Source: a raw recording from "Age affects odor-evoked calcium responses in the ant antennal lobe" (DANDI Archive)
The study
The authors image calcium in the antennal lobe of living clonal raider ants (Ooceraea biroi) given one of five general odorants, two alarm pheromones or paraffin oil solvent. They ask whether odour coding differs between young, nurse-like ants (about two weeks old) and older, forager-like ants (about two months old).

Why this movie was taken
It is one of many recordings across ages, odours and concentrations (3% or 48%), not chosen for what it shows. This worker is 18 days old (clonal line B; ie1-DsRed, ObirOrco-QF2, 15xQUAS-GCaMP6s) and is given 48% isopropanol, triggered from 2.4 to 7.4 s. Two-photon GCaMP6s reports calcium in Orco-positive olfactory sensory axons in the glomeruli. Right lobe; up is lateral, right is anterior, though the picture may be rotated or mirrored. Top row: mean of 4 planes 25-70 µm deep; bottom: 4 planes 85-130 µm deep. Left: fluorescence, contrast set separately per row. Right: dF/F against the first 3 volumes (dark grey no change, brighter a rise, black a fall). 40 volumes, 1.21 s apart, 0-47.18 s; 0.385 µm per pixel. Only 8 of 33 planes are used, so some glomeruli are missed. Planes are aligned in x and y only: depth shifts can cause flicker or lobe-wide mottling, and bleaching slow dimming.

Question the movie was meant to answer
Does calcium in the antennal lobe change around the isopropanol stimulus in this young ant, and if so where, when and for how long?

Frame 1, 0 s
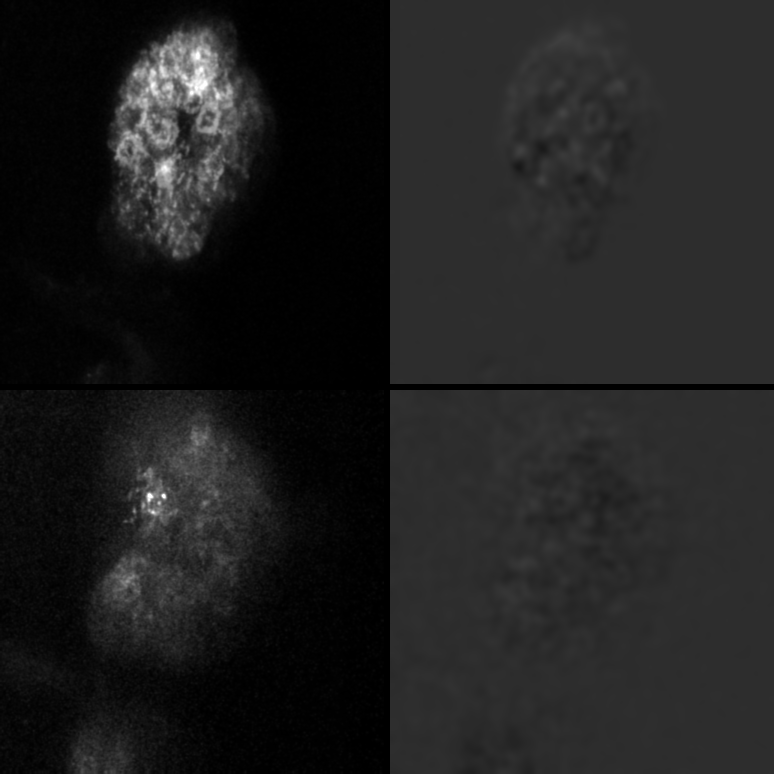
The antennal lobe is at rest, about 2.4 s before the isopropanol trigger. It is the ant's first olfactory relay. Sensory neurons in the antenna express odorant receptors together with the co-receptor Orco, and their axons sort by receptor type into glomeruli, where they synapse onto projection neurons and local interneurons. In other work, this species has roughly 500 glomeruli. An odorant that opens the receptors makes the axons fire, and calcium enters their terminals. GCaMP6s therefore reports the input to each glomerulus, not the output of the lobe.

In the shallow planes, labelled axons form tightly packed glomeruli, several with bright rims around dimmer centres. The terminals probably line the glomerular rind, leaving a core of unlabelled partner neurites. The deeper planes are dimmer and less resolved, partly through light scattering, with a cluster of intense puncta that may be axon bundles or dense terminals. This brightness combines resting calcium with reporter and axon density, so it does not identify active glomeruli.

The dF/F maps show only weak mottling at both depths, with no glomerulus standing out. The coming test is whether concentrated isopropanol recruits a few glomeruli or many, and how long their calcium stays raised.

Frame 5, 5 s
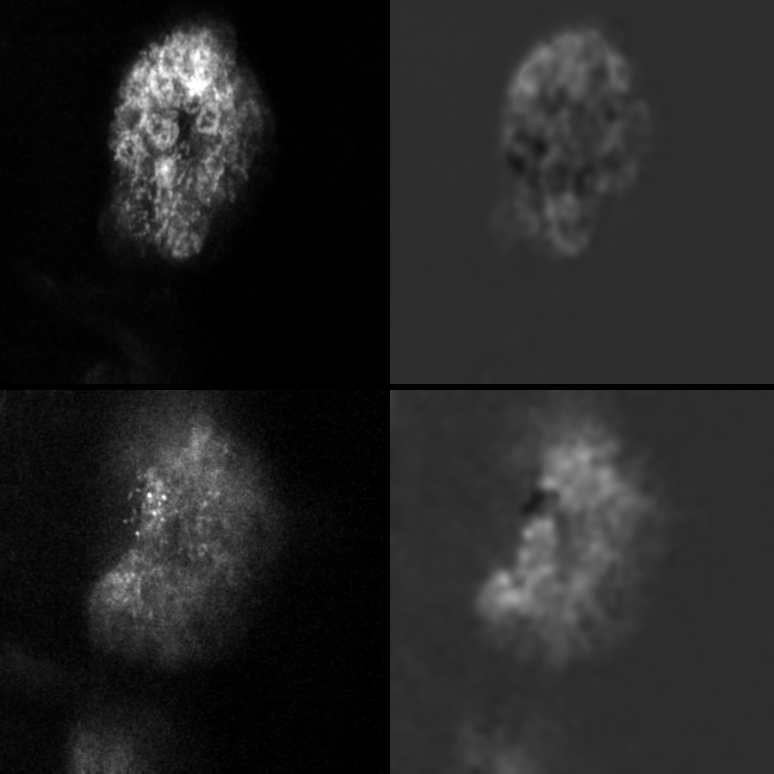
Sensory axons feeding much of the deep antennal lobe begin to respond about 2.4 s after the trigger. GCaMP6s rises across most of the deep neuropil within one volume, by about a third on average and more in the posterior-medial bulge and lateral neuropil, while the preceding volume, also after the trigger, is up by less than 10%. The shallow rise is smaller and patchy, strongest near the lobe margin, where it reaches about 20%.

The lag is probably odour travel time. Once isopropanol arrives, Orco neurons feeding many glomeruli would fire together, letting calcium into their terminals. High concentrations can recruit additional, lower-affinity receptors (PMC10317235).

Tissue moving in depth explains little of this step. The shallow ring-shaped glomeruli keep their outlines, the brightest deep puncta stay in place, and the small dark patch beside them is no deeper than the mottling before the trigger. A new bright spot near the puncta may be an axon or terminal filling with calcium. Faint brightening also reaches labelled tissue toward the midline, which could be the opposite lobe. An odour-driven signal should keep building while the odour lasts and decay afterwards.

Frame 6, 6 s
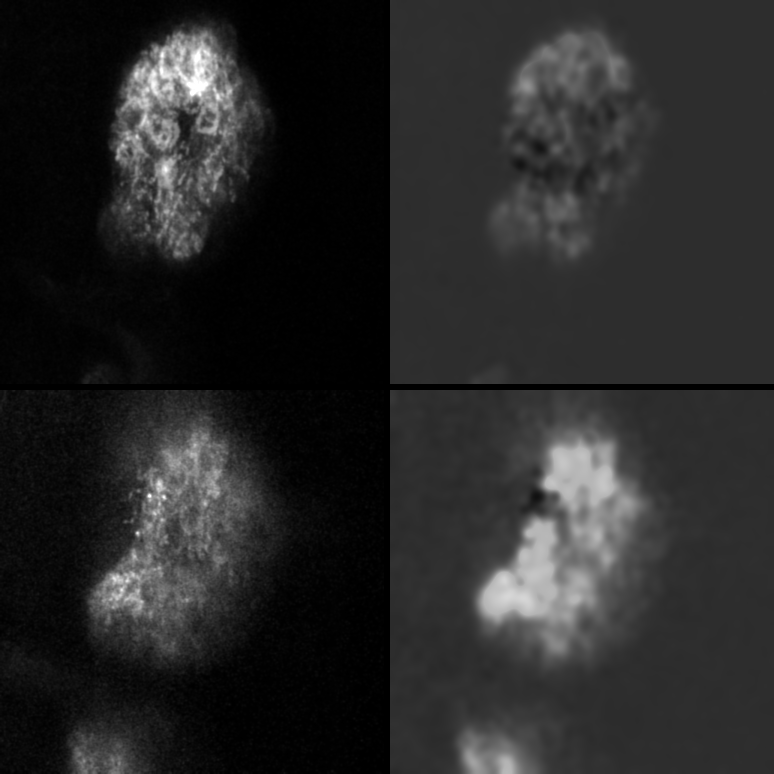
Sensory axons in the deep antennal lobe are responding more strongly about 3.6 s after the trigger, with the odour still on. GCaMP6s climbs steeply in the lateral deep neuropil, in a band beside the intense puncta and in the posterior-medial bulge, which has more than doubled its resting signal, while the anterior side rises less. Broad but uneven recruitment suggests that many receptor types are driven, some much more strongly. Blurring at this depth prevents a count of glomeruli.

Tissue displacement explains this step poorly: the shallow ring-shaped glomeruli and deep puncta largely hold their positions between volumes. In the shallow lobe the lateral rise barely grows, but the dim posterior-medial edge roughly doubles its rise, to about 45%. The dark patch beside the puncta is still little deeper than the mottling before the trigger.

The separate labelled tissue toward the midline now nearly doubles its signal, a volume behind the main lobe. It could be the opposite lobe receiving odour input. Decay after odour offset remains the key test.

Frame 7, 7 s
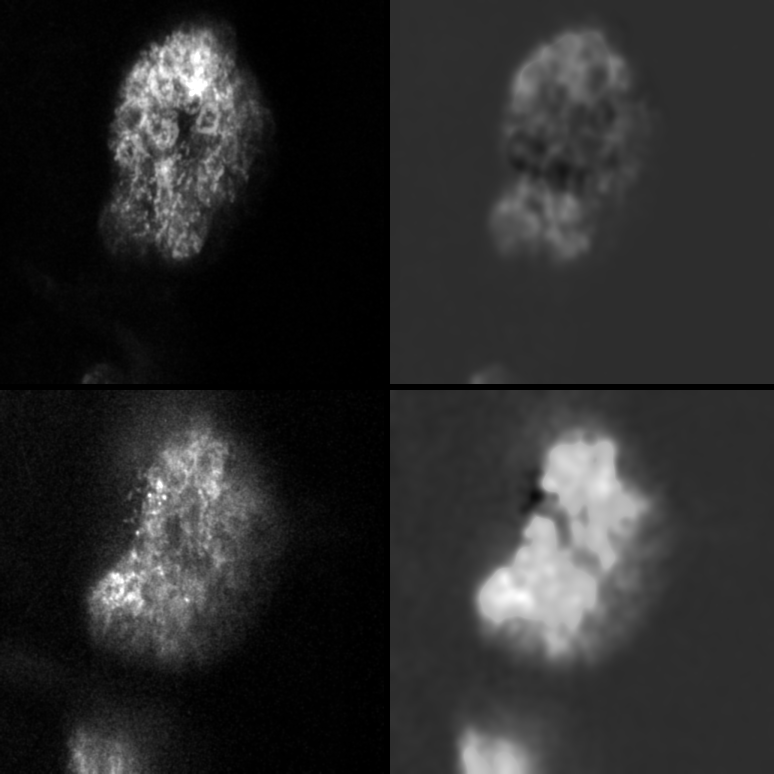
Isopropanol input to the deep antennal lobe is still building about 4.8 s after the trigger, just before the scheduled odour offset. Sensory terminals in the central and anterior neuropil, which lagged a volume ago, now show a strong GCaMP6s rise, while the posterior-medial bulge climbs highest and shows bright terminals around a dimmer core in raw fluorescence. Landmarks at both depths stay in place, so calcium accumulation explains this step better than movement. Continued firing probably adds calcium, and slow GCaMP6s kinetics would stretch the climb, so late-rising glomeruli need not have been recruited late.

Recruitment remains uneven: a narrow strip between the lateral and medial territories rises much less, perhaps weakly driven glomeruli or sparsely innervated core. The shallow lobe gains modestly, mainly above the posterior-medial bulge, suggesting a responding region that extends upward or light from below. The tissue toward the midline strengthens in parallel, consistent with bilateral odour input.

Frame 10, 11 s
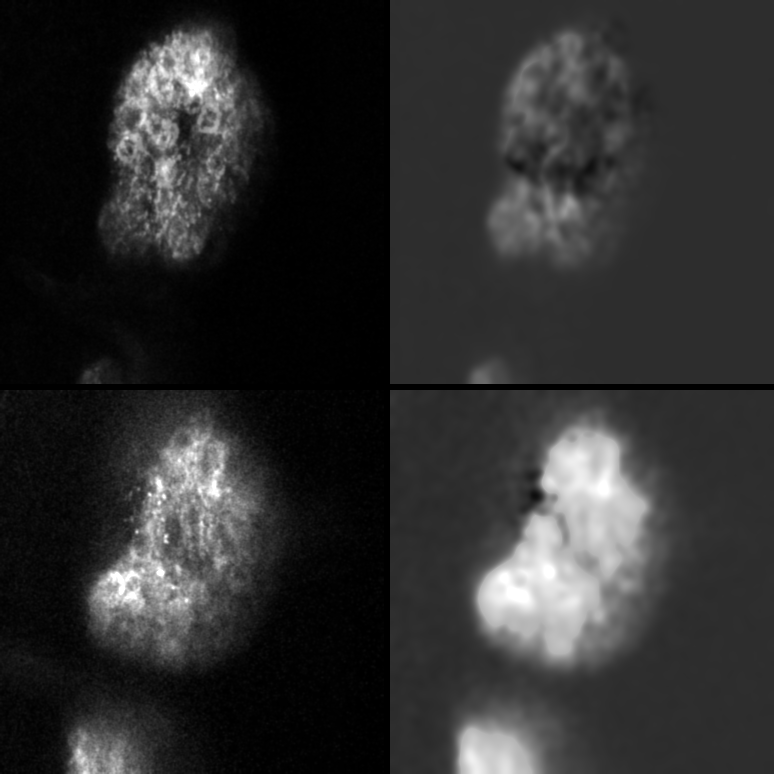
Sensory terminals in the deep antennal lobe are holding their calcium high and still adding a little, although the isopropanol was scheduled to end about 3.5 s ago. GCaMP6s keeps strengthening in the posterior-medial bulge and in a focus in the anterior-lateral neuropil. The weaker strip between the two territories narrows, and the anterior margin fills in. The climb is now much slower than at onset, so the response seems to be nearing a plateau.

The absence of decay does not yet count against an odour response. If the odour reached the antenna about 2 s late, it would also leave late, and GCaMP6s stays bright for a second or more after firing stops. Lingering vapour or prolonged receptor activity could extend the signal further.

The shallow lateral rise becomes patchier, while the posterior-medial one grows to about double its resting signal. Ring-shaped glomeruli and deep puncta change in clarity, so a small depth shift probably explains some of the local changes. The tissue toward the midline has climbed faster than the main lobe over this interval, from about 150% to nearly 280% above rest.

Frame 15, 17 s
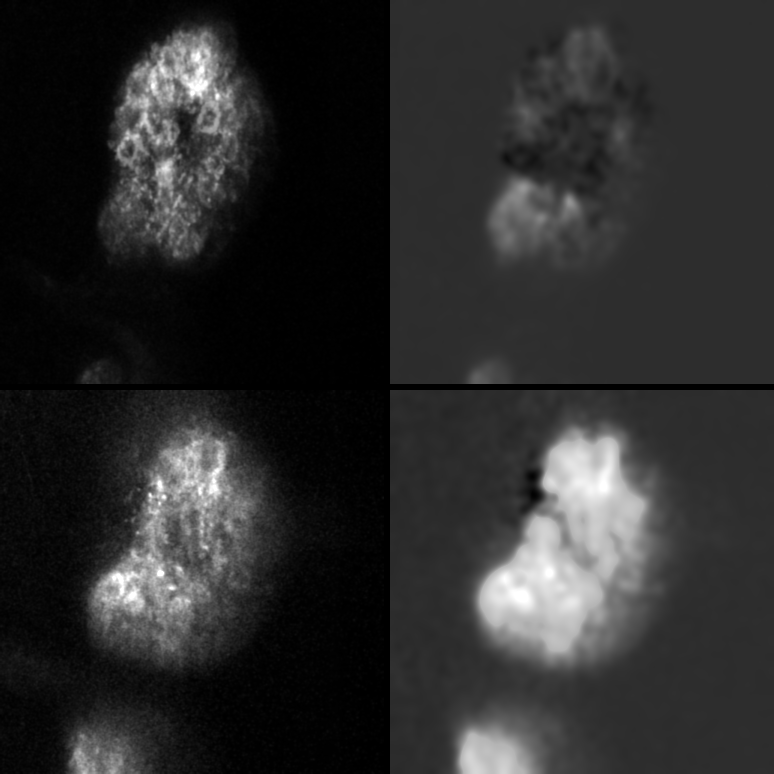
Isopropanol-driven calcium in the deep antennal lobe is starting to decline unevenly, nearly 10 s after the scheduled odour offset. Sensory terminals in the anterior and central-lateral neuropil lose some of their rise, having peaked at about 12 s. The weak strip between the two territories reopens and gaps appear along the anterior side, while the posterior-medial bulge, which peaked 2-3 s later, stays near its plateau. Slow GCaMP6s decay and a 2 s delivery lag no longer seem enough to explain this persistence. Lingering vapour or prolonged receptor firing is more likely; strong odour prolongs sensory firing in flies too (PMC4994068).

In the shallow lobe, the lateral rise fades gradually to about 5%, and part of the central neuropil slips a few per cent below baseline, but the posterior-medial rise persists at about double its resting signal. Inhibition of axon terminals could lower calcium centrally, but the ring-shaped glomeruli keep their outlines and the fall is small enough for bleaching or a slight depth shift. A dark patch beside the deep lateral neuropil is now clearly below baseline. The tissue toward the midline has already lost about a quarter of its peak rise, ahead of the main lobe.

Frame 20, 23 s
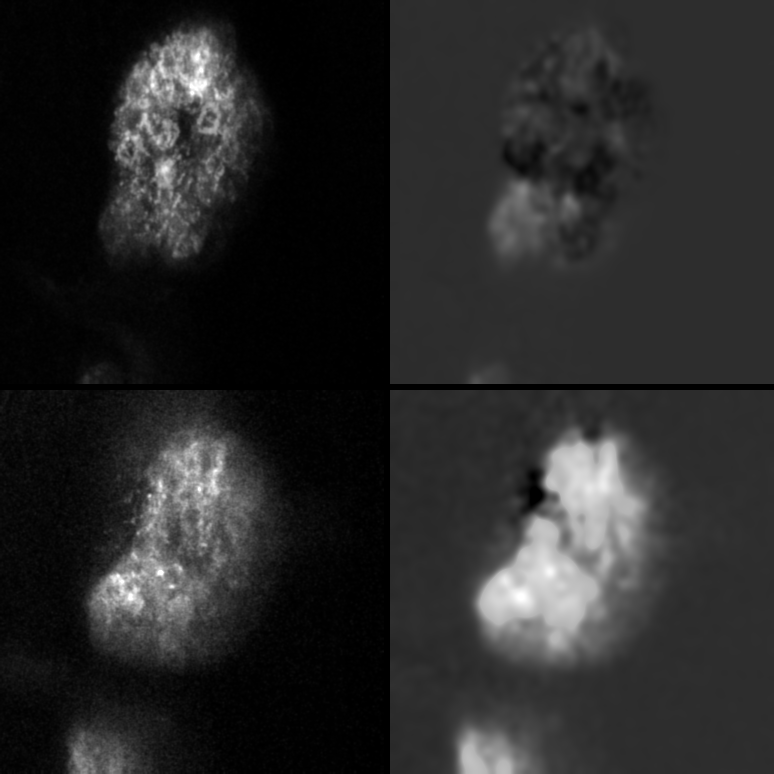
Calcium in the deep sensory terminals keeps falling, yet about 16 s after the scheduled odour offset roughly two thirds of the peak rise remains. Most of this interval's loss comes between about 18 and 21 s, after which the signal nearly levels off. It is clearest in the central-anterior neuropil, where gaps widen, and along the medial edge of the posterior-medial bulge. The bulge core stays highest. The tissue toward the midline falls more smoothly and further, to under half its peak. If it is the opposite lobe, the two antennae may clear the odour at different rates. Lingering vapour or slow receptor shut-off could both explain the long tail in the main lobe.

In the shallow lobe, the posterior-medial rise weakens, the lateral rise is essentially gone, and about half of the neuropil sits at or below baseline. Bleaching or inhibition of terminals could contribute. The deep loss beside the lateral neuropil deepens as the intense puncta there dim, and a weaker one appears at the lateral tip. These patches suggest slow depth drift or a local fall in brightness, so not every change here is the odour response.

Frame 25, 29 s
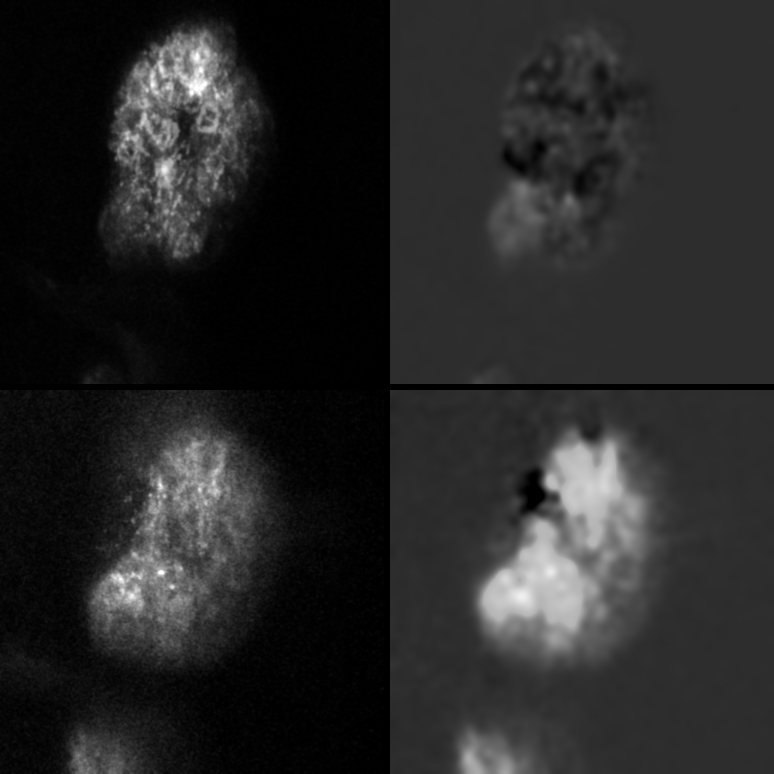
Calcium in the deep sensory terminals holds nearly level until about 25 s and then drains again, yet about half or more of the peak rise remains nearly 22 s after the scheduled odour offset. Relative to its peak, GCaMP6s falls most in the lateral neuropil, somewhat less in the posterior-medial bulge and least in the central-anterior neuropil, so no territory is simply holding on. The bulge stays brightest mainly because it started highest. Bleaching would take the most from the strongest signals and could add to the fall, but the pause and renewed decline fit a fading input better, perhaps lingering vapour thinning at the antenna.

The intense deep puncta stay in place but dim, several falling well below their starting brightness. The losses beside the lateral neuropil and at the lateral tip follow from this local dimming, which could be slow depth drift or a real fall in those processes.

The shallow posterior-medial rise weakens with the deep lobe, and the tissue toward the midline fades faster, to about 30% of its peak. Some central shallow patches sink a little further below baseline, through depth drift, bleaching or possibly inhibition.

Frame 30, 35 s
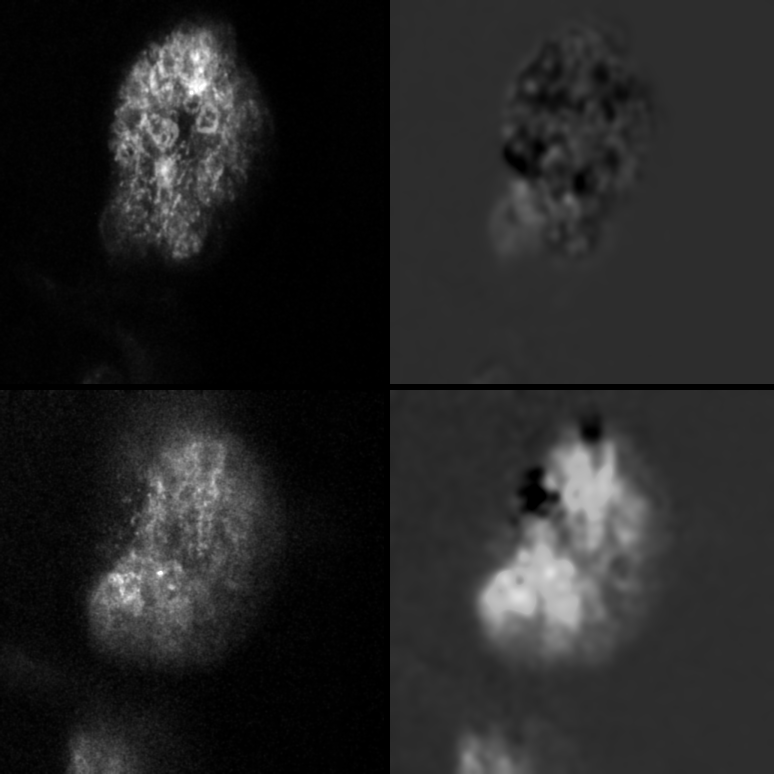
Calcium in the deep sensory terminals is still draining slowly, with no sudden shut-off, and a clear rise remains about 28 s after the scheduled odour offset. All the responding territories share the decline: GCaMP6s weakens further in the lateral neuropil and around the edges of the posterior-medial bulge, whose strong signal contracts toward separate cores. The gaps in the central-anterior neuropil look dark beside the bulge but are still 30-40% above baseline. Each territory keeps about a third to a half of its own peak, the bulge a little more and the lateral neuropil a little less. This fits one fading input read out by axons of differing response strength, with modest differences in sensitivity or shut-off rate.

The shallow posterior-medial rise fades in parallel, while the tissue toward the midline is down to about a fifth of its peak. The losses beside the lateral neuropil and at the lateral tip grow as the response shrinks. Slow depth drift probably contributes there, so neither the remaining rise nor the shallow sub-baseline patches can be read purely as calcium.

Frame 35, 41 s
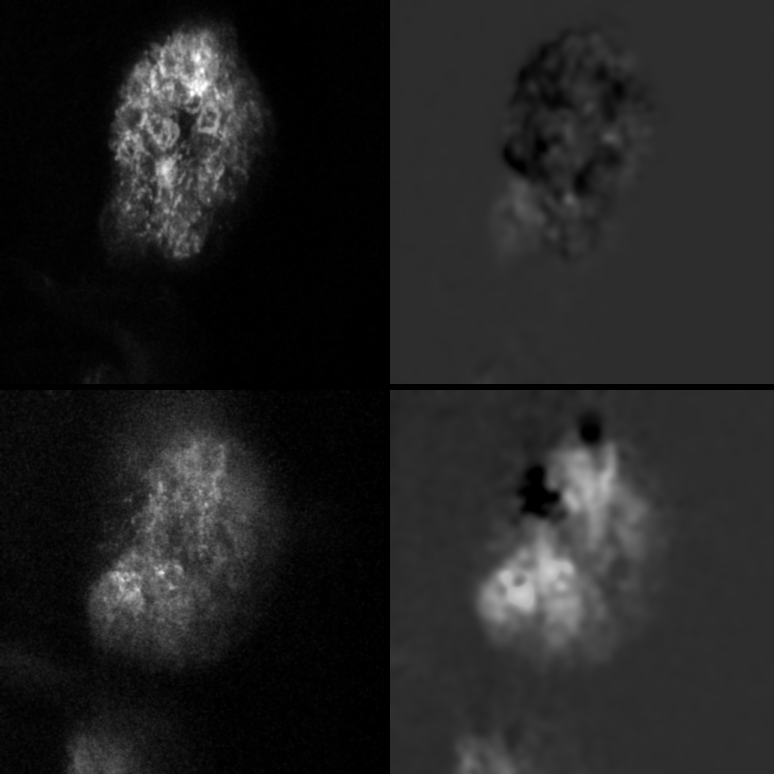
Calcium in the deep sensory terminals keeps falling without a break, but about 34 s after the scheduled odour offset it is still above baseline. The lateral neuropil loses a larger share of its remaining rise than the bulge core, its signal thinning to strands. The posterior-medial bulge dims from its edges, leaving rounded cores around small dim pockets. These may be separate glomeruli or clusters whose axons were driven hardest, emerging as weaker neighbours fade. Some gaps in the central-anterior neuropil are now within about 15-20% of baseline. The tissue toward the midline and the shallow posterior-medial rise dim too, so fading odour input remains the simplest explanation.

The losses beside the lateral neuropil and at the lateral tip keep their places and deepen slightly. Falling calcium could partly unmask an older displacement there, and continuing drift could add to it. About two thirds of the shallow lobe now sits below baseline and the fall is more even, which suits bleaching better than inhibition of particular glomeruli, though the deep puncta's dimming and small changes in the mottling allow a slight depth shift.

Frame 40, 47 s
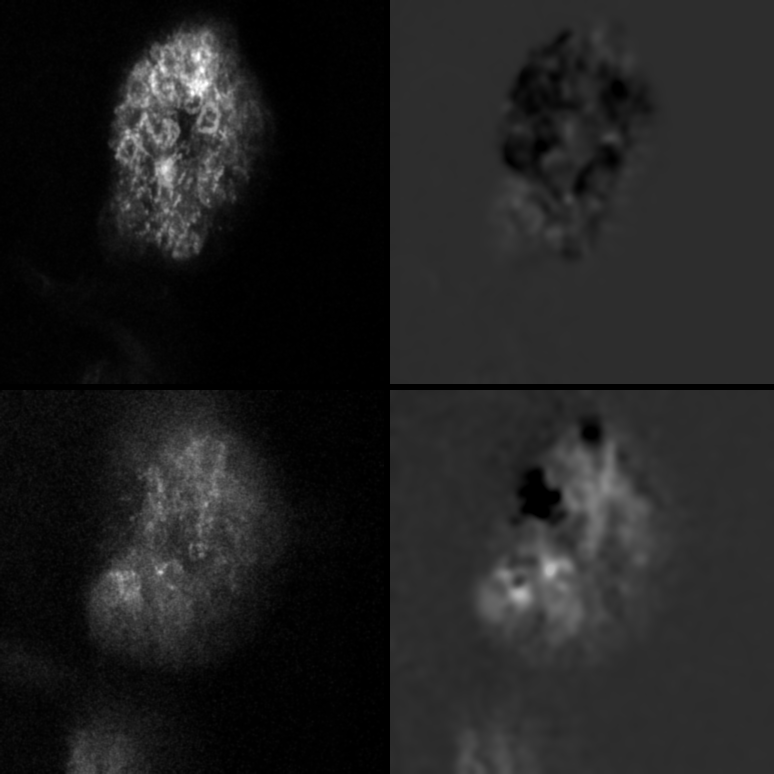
Calcium in the deep sensory terminals is approaching baseline but has not fully recovered nearly 40 s after the scheduled odour offset. The lateral neuropil keeps only faint strands of GCaMP6s rise, and the posterior-medial bulge has shrunk to two small foci in a weak surround. These axons were probably driven most strongly or are slowest to shut off. The shallow posterior-medial rise and the tissue toward the midline are almost gone, again consistent with a fading input.

The bulge falls faster in the final volume than before it. A small ring-shaped glomerulus in the central deep neuropil comes and goes from about 44 s and is clear at the end, so the focal depth may be wavering. The two foci may be partly displaced structure.

Overall, the deep lobe responds broadly but unevenly from about 2.4 s after the trigger, peaks at about 12-15 s and decays over more than 30 s. The shallow lobe also responds: briefly and weakly at its lateral side, and for much longer posterior-medially, where the signal doubles. The timing, the build-up with steady landmarks and the slow decay make odour-driven calcium much likelier than movement, although this recording alone contains no solvent trial.

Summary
Orco-positive sensory neurons carry odour signals from the antenna into the antennal lobe's glomeruli. When receptors drive firing, calcium enters the axon terminals and GCaMP6s brightens, so the movie reports sensory input, not lobe output. The lobe was quiet at 0 s. From about 5 s, some 2.4 s after the trigger, calcium rose across much of the deep neuropil while landmarks stayed mostly steady. It was unevenly distributed, strongest in the posterior-medial bulge, which reached nearly four times its resting signal. Input peaked at about 12 s in the anterior and lateral neuropil and 14-16 s in the bulge, then fell unevenly in time, with a pause near 21-25 s. The main lobe kept about half its peak rise at 29-30 s and 10-20% at 47 s. The shallow lobe showed a brief lateral rise of about 25%, gone by 23 s, and a longer posterior-medial one that doubled the signal there. Later much of it fell slightly below baseline, probably through bleaching and depth drift.

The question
Largely answered for this ant. Calcium rises around the stimulus, mainly in the deep lobe, from about 5 s. It nears a plateau by 11 s, then decays for more than 30 s without fully recovering. The 0 and 7 s frames show the onset; 17, 35 and 47 s show the graded decline. A second isopropanol recording of this ant shows a similar deep pattern, smaller (about 60% against 160% on average) and faster to fade, and two other young ants also respond to isopropanol. The same ant given propionic acid on the same schedule shows no such rise, only a general fall, so the trigger and airflow alone do not explain it. None of these is a solvent trial. The dark patches beside the lateral neuropil and at the lateral tip deepen gradually. They darken in this ant's other two recordings too, even with propionic acid, so they are probably drift or bleaching rather than isopropanol inhibition. Deep blur and skipped planes prevent a glomerulus count. The movie cannot address age.

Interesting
1. The posterior-medial bulge stays brightest longest, mostly because its response is largest. Relative to its own peak it fades only modestly more slowly than the lateral neuropil. Its axons may be more sensitive to isopropanol, with slower shut-off a smaller factor. I am confident of the larger response, less so of the slower decay or the final foci. A concentration series with vapour measured at the antenna would separate the two.

2. The tissue toward the midline responds with its own timing. It starts about one volume later than the deep lobe, peaks at about 11 s and falls to half by 23 s, against 29-35 s in the main lobe. If it is the opposite lobe, the two antennae may have met or cleared the odour differently. I am fairly sure of the timing, not of the tissue's identity, and it lies at the edge of the field. Imaging both lobes while covering one antenna would test this.

3. The deep recruitment looks broad, whereas in other work on this ant alarm pheromones activated only a few glomeruli. Concentrated isopropanol may recruit low-affinity receptors, or blur may spread the signal from fewer glomeruli. My confidence is low. Comparing 3% and 48% isopropanol with solvent, using all planes and depth correction, would help.

